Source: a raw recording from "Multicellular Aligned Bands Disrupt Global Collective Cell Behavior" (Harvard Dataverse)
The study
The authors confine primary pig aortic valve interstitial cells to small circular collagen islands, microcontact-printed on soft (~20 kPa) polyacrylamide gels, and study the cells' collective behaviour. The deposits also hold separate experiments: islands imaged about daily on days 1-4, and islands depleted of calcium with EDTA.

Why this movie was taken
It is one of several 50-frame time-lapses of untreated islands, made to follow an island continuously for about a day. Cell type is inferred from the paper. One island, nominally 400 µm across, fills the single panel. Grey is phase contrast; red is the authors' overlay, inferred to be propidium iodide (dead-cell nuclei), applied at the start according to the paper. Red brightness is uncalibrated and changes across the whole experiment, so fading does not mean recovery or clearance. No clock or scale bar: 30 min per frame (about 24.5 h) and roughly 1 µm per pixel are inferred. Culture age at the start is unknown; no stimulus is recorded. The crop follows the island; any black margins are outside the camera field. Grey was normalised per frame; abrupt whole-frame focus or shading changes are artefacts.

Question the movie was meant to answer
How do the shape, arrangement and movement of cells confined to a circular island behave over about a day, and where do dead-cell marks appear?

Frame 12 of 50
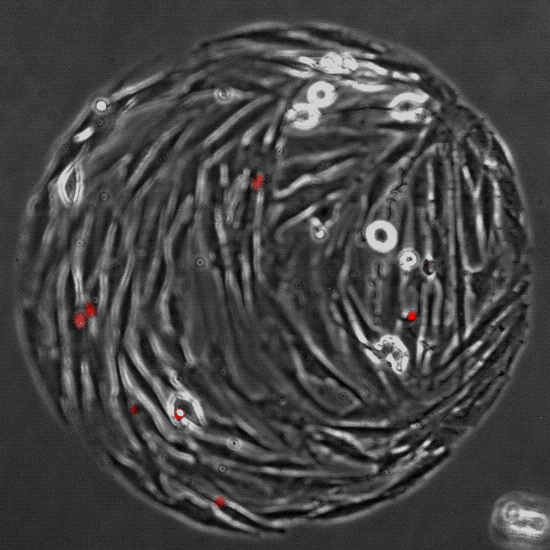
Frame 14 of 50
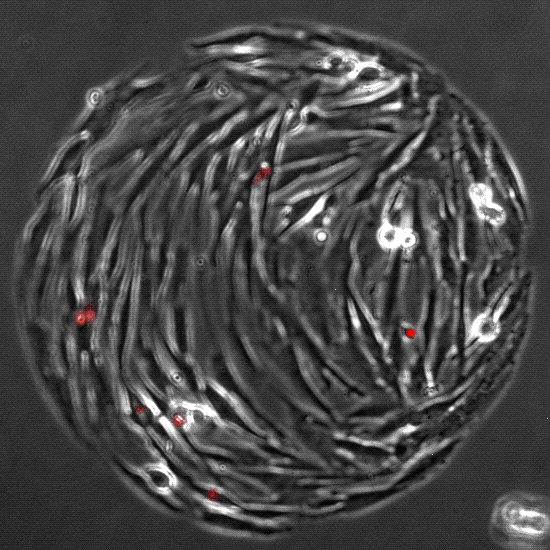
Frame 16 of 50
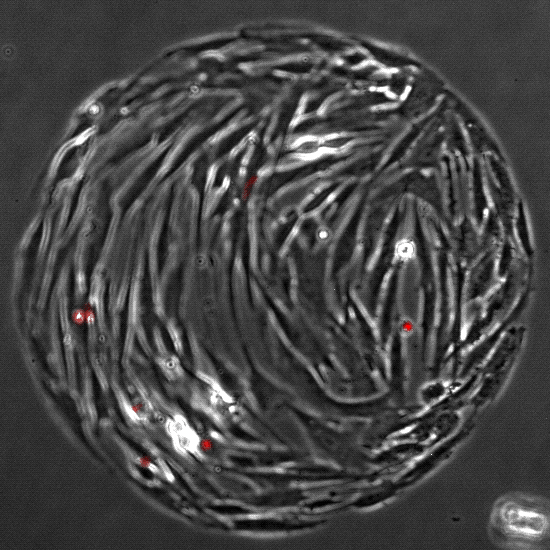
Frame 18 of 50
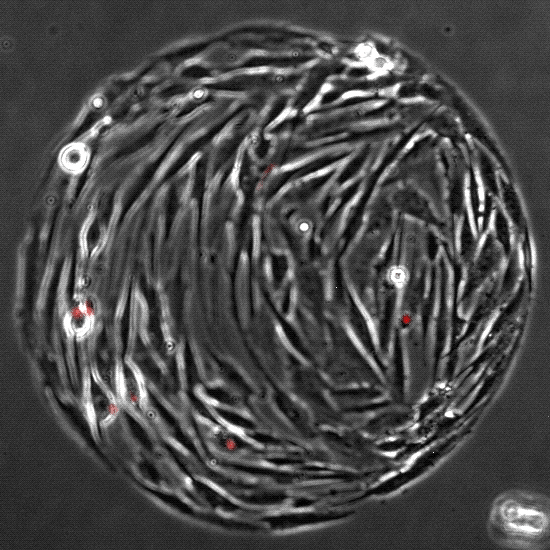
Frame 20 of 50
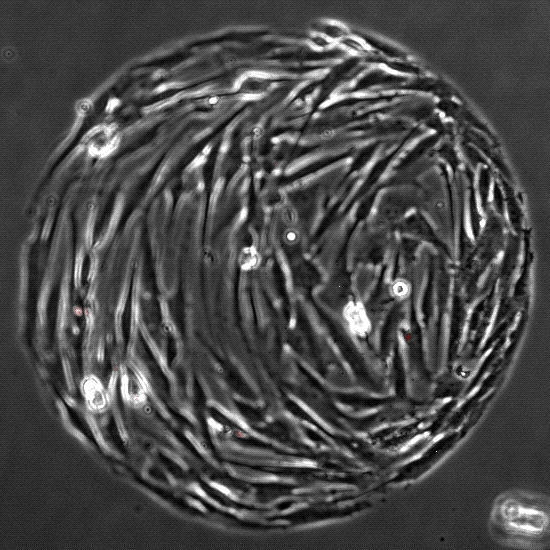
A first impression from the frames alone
Dead nuclei may be engulfed by living cells that go on to divide. Seen: at frame 12 a lens-shaped rounding cell encloses a refractile dot carrying the stain. By frame 13 it is a doublet with the mark at one lobe, and by frame 14 it is flattening. At frames 15 and 19-20 rounding cells again surround marks. Late in the movie two marks sit in clusters of dark granules (frames 47-50). Known: fibroblast-like cells can act as non-professional phagocytes. Inference: some marks may be cargo inside living hosts. That would explain why adjacent marks move in different directions, and why a mark inside a rounding cell does not mean that cell is dead. Remnants lying above or below the cells would look similar in projection.

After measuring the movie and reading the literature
Dead-cell stain at the edge of dividing cells
In a sheet of pig heart-valve cells, one of six tracked specks of dead-cell stain sat at the edge of a cell that rounded up and appeared to divide, but the flat images cannot show whether it was swallowed, stuck on top, or there by chance.

The claim, that living cells swallow dead nuclei and then divide, needs a view in depth, a phagosome dye or an engulfment block. None exists here, so it is untested. The one supporting test I could run, whether marks overlap rounding cells more than chance, did not replicate.

What is seen: of six early marks tracked in this island, one stays with a rounding cell. At frame 12 a lens-shaped cell carries a stained refractile body on its inner rim, at frame 13 the figure is two-lobed with the mark at one lobe, and at frame 14 it flattens with the mark at its edge. Division is inferred from one two-lobed frame at 30-minute spacing. A second mark lies within rounded outlines at frames 15 and 19-20, but no daughters can be assigned and it ends 7 px from its start. A third, said to be surrounded, lies between two rounding cells. Two late marks sit by dark granules, but stain is undetectable in frames 21-25, so their history is inferred.

One mark does travel far: 323 px out and back for 50 px net, while neighbours do otherwise. Drift cannot explain that. Tissue matching failed to identify its carrier, however.

Chance is a serious rival. Counting whole tracks, 4 of 6 in this island overlap a cell-sized rounding footprint, against 2.4-3.5 expected. Overlap lasting two consecutive frames is 3-4 of 6 against 0.7-1.1, beyond all rotations with one mask but p=0.10 with the other. In the other islands it is 0-3 of 12, 0 of 4 and 0-2 of 9, all consistent with chance. By eye, one mark in island 8-1 shows a similar rim-bound sequence. That makes 2 of 31 tracked marks.

Projection alone could produce these pictures: a remnant above, below or wedged beside a rounding cell looks enclosed. The rim position and the dot that stays refractile after flattening fit that reading at least as well as engulfment. I put internalisation near 35%.

The idea is not new in kind. PMC7864402 shows fibroblasts engulfing homotypic corpses, and mitotic cells enclosing them in z-stacks; PMC9816111 films neural progenitors dividing with internalised cells. Only the valve-cell setting and live following through division would be left, and neither is proven. The source paper could not be read. What survives is a caution for this dataset: some marks move, so where a mark lies hours later need not be where the cell died, and a mark over a rounding cell does not prove that cell dead.

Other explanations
1) Remnants stuck to the dorsal surface or wedged between cells, moved and lifted by them (about 40%). For: rim positions of A and of the 8-1 mark, dot refractile after flattening. Against: nothing decisive; it predicts the same projections.
2) Chance projection in a crowded layer (about 20% for A; higher for C and the 8-1 mark). For: overlap at chance in three other movies and with most masks in the main one. Against: A's match over three consecutive frames; 4/6 vs 0.7 with one mask.
3) Red marks the host's own nucleus, meaning leaky live cells or a different stain (about 10%). For: round nucleus-sized marks, and B moves like a migrating cell. Against: A is a small eccentric refractile body in a larger cell, and only one lobe carries red.
4) Artefact of drift or misregistration (under 5%): sampled steps at the off-island fiducial are about 1-4 px, and marks move in opposite directions in the same frames.

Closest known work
Nearest, opened: PMC7864402. Three normal human fibroblast lines and two epithelial lines engulf homotypic dead cells; uptake rises toward G2; z-stacks show a mitotic cell enclosing a corpse, with the quantified mitotic work in epithelial lines (BEAS, HEK293). Same: mesenchymal uptake of homotypic corpses; mitotic hosts. Differs: human cells, corpses added, z-stack proof; passages searched show no following of a corpse into daughters. What would be left as new: the valve-cell setting and live following through division, neither of which is proven here.
PMC9816111 (opened): filmed mouse cortical progenitors dividing with internalised cells (57% of structures persist through mitosis), with cytokinesis defects. Differs: mutant neural tissue, entosis-like.
PMC8325834 (opened): primary fibroblasts engulf leukocytes at 1.4%.
PMC3312890 (opened): astrocytes engulf corpses and keep them undegraded for days.
PMC5712531 (opened): review; fibroblast efferocytosis known for half a century.
PMC5505699, PMC11390485 (abstract openings only): mitosis-driven entosis; stem-cell corpse clearance.
No valve-interstitial-cell case in the searches.

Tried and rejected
Enrichment of marks at rounding cells: depends on the mask in the main movie and absent in the other three. The strong island 8-1 count at the low threshold (37/225 vs 10.2) was rejected because many hits are the marks' own bright round dead bodies; it vanishes with cell-sized footprints. Template matching to show co-movement: unreliable, and largely disagreed with B's motion. Mark C as a dividing host: no doublet. Mark B inside a rounding cell at f19: it lies between two.

